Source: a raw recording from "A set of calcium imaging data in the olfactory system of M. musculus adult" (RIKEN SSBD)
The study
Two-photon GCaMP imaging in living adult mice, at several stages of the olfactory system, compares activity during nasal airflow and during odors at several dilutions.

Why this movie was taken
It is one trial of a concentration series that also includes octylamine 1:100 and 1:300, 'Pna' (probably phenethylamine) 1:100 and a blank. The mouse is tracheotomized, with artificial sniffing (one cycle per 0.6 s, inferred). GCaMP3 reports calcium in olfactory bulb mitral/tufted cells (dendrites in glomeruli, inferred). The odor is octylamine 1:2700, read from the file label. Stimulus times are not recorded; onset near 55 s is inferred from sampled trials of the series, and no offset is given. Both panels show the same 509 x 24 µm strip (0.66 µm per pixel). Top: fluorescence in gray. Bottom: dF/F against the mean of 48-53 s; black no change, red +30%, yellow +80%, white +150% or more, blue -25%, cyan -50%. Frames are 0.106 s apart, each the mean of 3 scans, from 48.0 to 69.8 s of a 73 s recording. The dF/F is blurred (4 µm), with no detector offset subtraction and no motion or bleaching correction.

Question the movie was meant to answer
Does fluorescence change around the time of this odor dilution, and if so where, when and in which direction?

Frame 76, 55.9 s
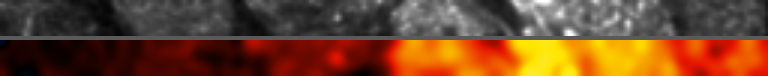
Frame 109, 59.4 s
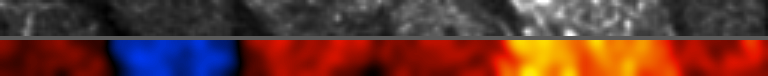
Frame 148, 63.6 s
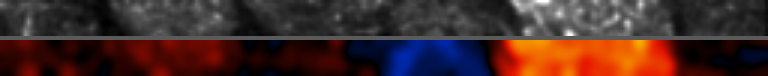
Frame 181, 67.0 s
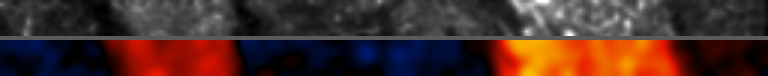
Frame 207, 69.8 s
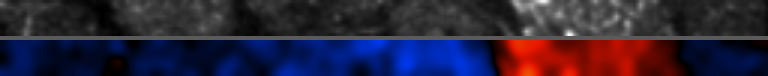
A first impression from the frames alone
One glomerulus apparently changes response sign with octylamine dilution, and also changes sign within this weak trial. Seen here: excitation to about 40% near 55.6 s, suppression from about 57 s, then a lasting overshoot. According to the earlier notes, the 60-61 s level in single trials is about 20% up at 1:100, slightly low at 1:300, 18% low at 1:2700 and unchanged in the blank. Suppression that is strongest at the weakest odor is the reverse of the usual idea that inhibition grows with concentration. Inference: weak odor may hyperpolarize or block these sensory neurons, or recruit inhibition that strong drive overcomes. Trial order and contamination remain open.

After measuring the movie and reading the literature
One glomerulus brightens, then dims below baseline
In one trial of a mouse's olfactory bulb with the weakest of three amine-odor dilutions, one smell-processing cluster brightened, fell below its resting level and then overshot it; with one trial per dilution, whether dilution causes this cannot be told.

What cannot be tested comes first. There is one mouse, one strip and one trial per dilution, with no odor or airflow trace and no sensory-terminal recording. Dependence on dilution, and any mechanism, is therefore untested.

What is seen: before odor, fluorescence in every patch rises and falls with each 0.6 s artificial sniff, most strongly in the second. In the 1:2700 trial this patch rises to +32% at 55.4 s, drops below -5% from 57.3 s, reaches -30%, and averages +10% at 64-69 s. Its sniff modulation nearly vanishes at the trough. The result survives four region choices, two smoothing widths and no temporal smoothing at all, and motion is negligible. The averaging and excerpt could change sizes but not create this sign reversal.

Across the series the late-window numbers are as the first reader gave them: +24, -3 and -18% for 1:100, 1:300 and 1:2700, with -2% in the blank. Clear suppression during the presumed pulse occurs in 1 of 3 octylamine trials. The 1:300 value lies within the blank's own range of -5 to +3%, and that trial falls clearly lower only near 61.7 s, when other patches show offset changes. The early sign is positive in 3 of 3, so a change of first sign with dilution is not supported.

One reading (inferred) is that excitation gives way to suppression at different rates. Fits for 1:300 and 1:2700 share amplitude and asymptote, with time constants of 4.0 and 1.4 s. Against it, the 1:300 asymptote is extrapolated, and 1:100 settles at +19% instead.

Other measurements also go against a clean dilution effect. The blank excites patches 4 and 5 by about 20%. Five of six patches respond late at 1:100, whereas patch 1 responds earliest there. Patch 5 has three times more resting sniff modulation in octylamine trials than in blank or Pna, so residual odor or state may differ. Neighbours were most active at 1:2700, which fits lateral inhibition, but the blank raised them by 13% on average without lowering patch 2. Weak octylamine blocking sensory neurons is unlikely, since the same trial begins with excitation.

The nearest paper opened, PMC11908152, already names glomeruli suppressed at low and excited at high concentration; biphasic glomerular signals are published too (PMC8059884). What remains new is the order within one trial of one glomerulus. The source paper could not be read. Randomized repeats with a measured odor trace would decide.

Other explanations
Rivals can coexist, so likelihoods need not add to 100%.

1) Trial order, residual odor or unequal delivery rather than dilution (about 35% as the cause of the difference between trials). FOR: file numbers follow dilution order (acquisition order unknown); blank excites patches 4 and 5 by 19-20%; onsets in 1:100 are 1 s or more later than in 1:300 and 1:2700 in patches 2-6; patch 5's resting sniff modulation is 0.082-0.093 in octylamine trials and 0.028-0.030 in blank and Pna; patch 5 stays high at the end of 1:2700; patches 4-6 peak higher at 1:2700 than 1:100. AGAINST: patch 1 grows with nominal strength (6, 19, 38%) and responds earliest at 1:100 (55.8 s, against 57.1 and 59.9 s), so neither simple label reversal nor a simply late 1:100 pulse fits.

2) Inhibition from active neighbours (about 35% as contributor). FOR: patches 3-6 average +3, +15, +26% at 1:100, 1:300, 1:2700, inverse to patch 2. AGAINST: in the blank they average +13% and patch 2 does not fall; in Pna patches 3-6 average +3% and patch 2 +2%, uninformative; the deepest trough at 1:2700 comes while patches 4-6 fall; n = 3, 24 µm strip.

3) Separate offset-linked suppression (about 35% as contributor). FOR: patch 2 drops at 61.2-62.2 s in 1:2700 and 61.7 s in 1:300. AGAINST: 1:100 and Pna rise at that time; it cannot explain the suppression from 57.3 s.

4) Adaptation of sensory input, then recovery (about 20%). AGAINST: alone it returns to baseline unless airflow sensitivity adapts too.

5) Weak octylamine directly hyperpolarizes or blocks sensory neurons (about 8%). AGAINST: the same trial first excites the patch to +32%. Not excluded: no sensory recording.

6) Motion, bleaching, display or averaging (under 3% for the sign).

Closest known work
NEAREST, PMC11908152 (opened, passages): two-photon mitral/tufted glomeruli, awake mice; 92 'DI' glomeruli suppressed at a lower concentration and excited at the highest, mostly suppressed at 0.2 or 0.9% of saturated vapour; their model needs periglomerular cells for DI. Same: one glomerulus excited by strong and, late in the pulse, suppressed by weak odor. Differs: other odors, one amplitude per concentration; in passages read, no excitation before suppression within the weak trial. Left as new: only that within-trial order and the loss of sniff modulation, in one glomerulus and one trial.
PMC8059884 (opened, passages): biphasic glutamate input in 26/748 glomerulus-odor pairs; suppressed calcium nearly always with suppressed glutamate input, which speaks against purely postsynaptic lateral inhibition.
PMC5890244 (opened, passages): mitral/tufted cells 'flip' first-response polarity across concentrations; here the first sign is positive in 3 of 3.
PMC8474650 (opened, passages): 62/500 output measurements with complex dynamics not seen in the input, including off responses and polarity change on repetition.
PMC7335155 (opened, passages): antagonism in mixtures at sensory neurons; a different phenomenon.
PMC13116878 (not opened, search result): airflow-evoked basal glomerular activity.

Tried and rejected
Three-point crossing trend from my first draft: withdrawn, because its 3-SD threshold is also crossed by the blank. Could processing produce it? The per-frame test without temporal smoothing still shows every 57.5-61 s frame below zero; the crossing is the same within 0.2 s for four regions and one- or two-sniff averaging at -5%; the pre-odor reference is flat across sniffs (SD 0.8%). The 3-scan averaging, 4 µm blur and 48.0-69.8 s excerpt can change size and hide later recovery but not create a patch-limited sign reversal. Detector offset affects percentages only. Motion at most 0.25 native pixel. Duplicates none, saturation about 0.1%. Paused sniffing at the trough: rejected, other patches still show cycles. Label reversal: not favoured (patch 1). A first registration attempt failed, redone in a check. File _4 not available.

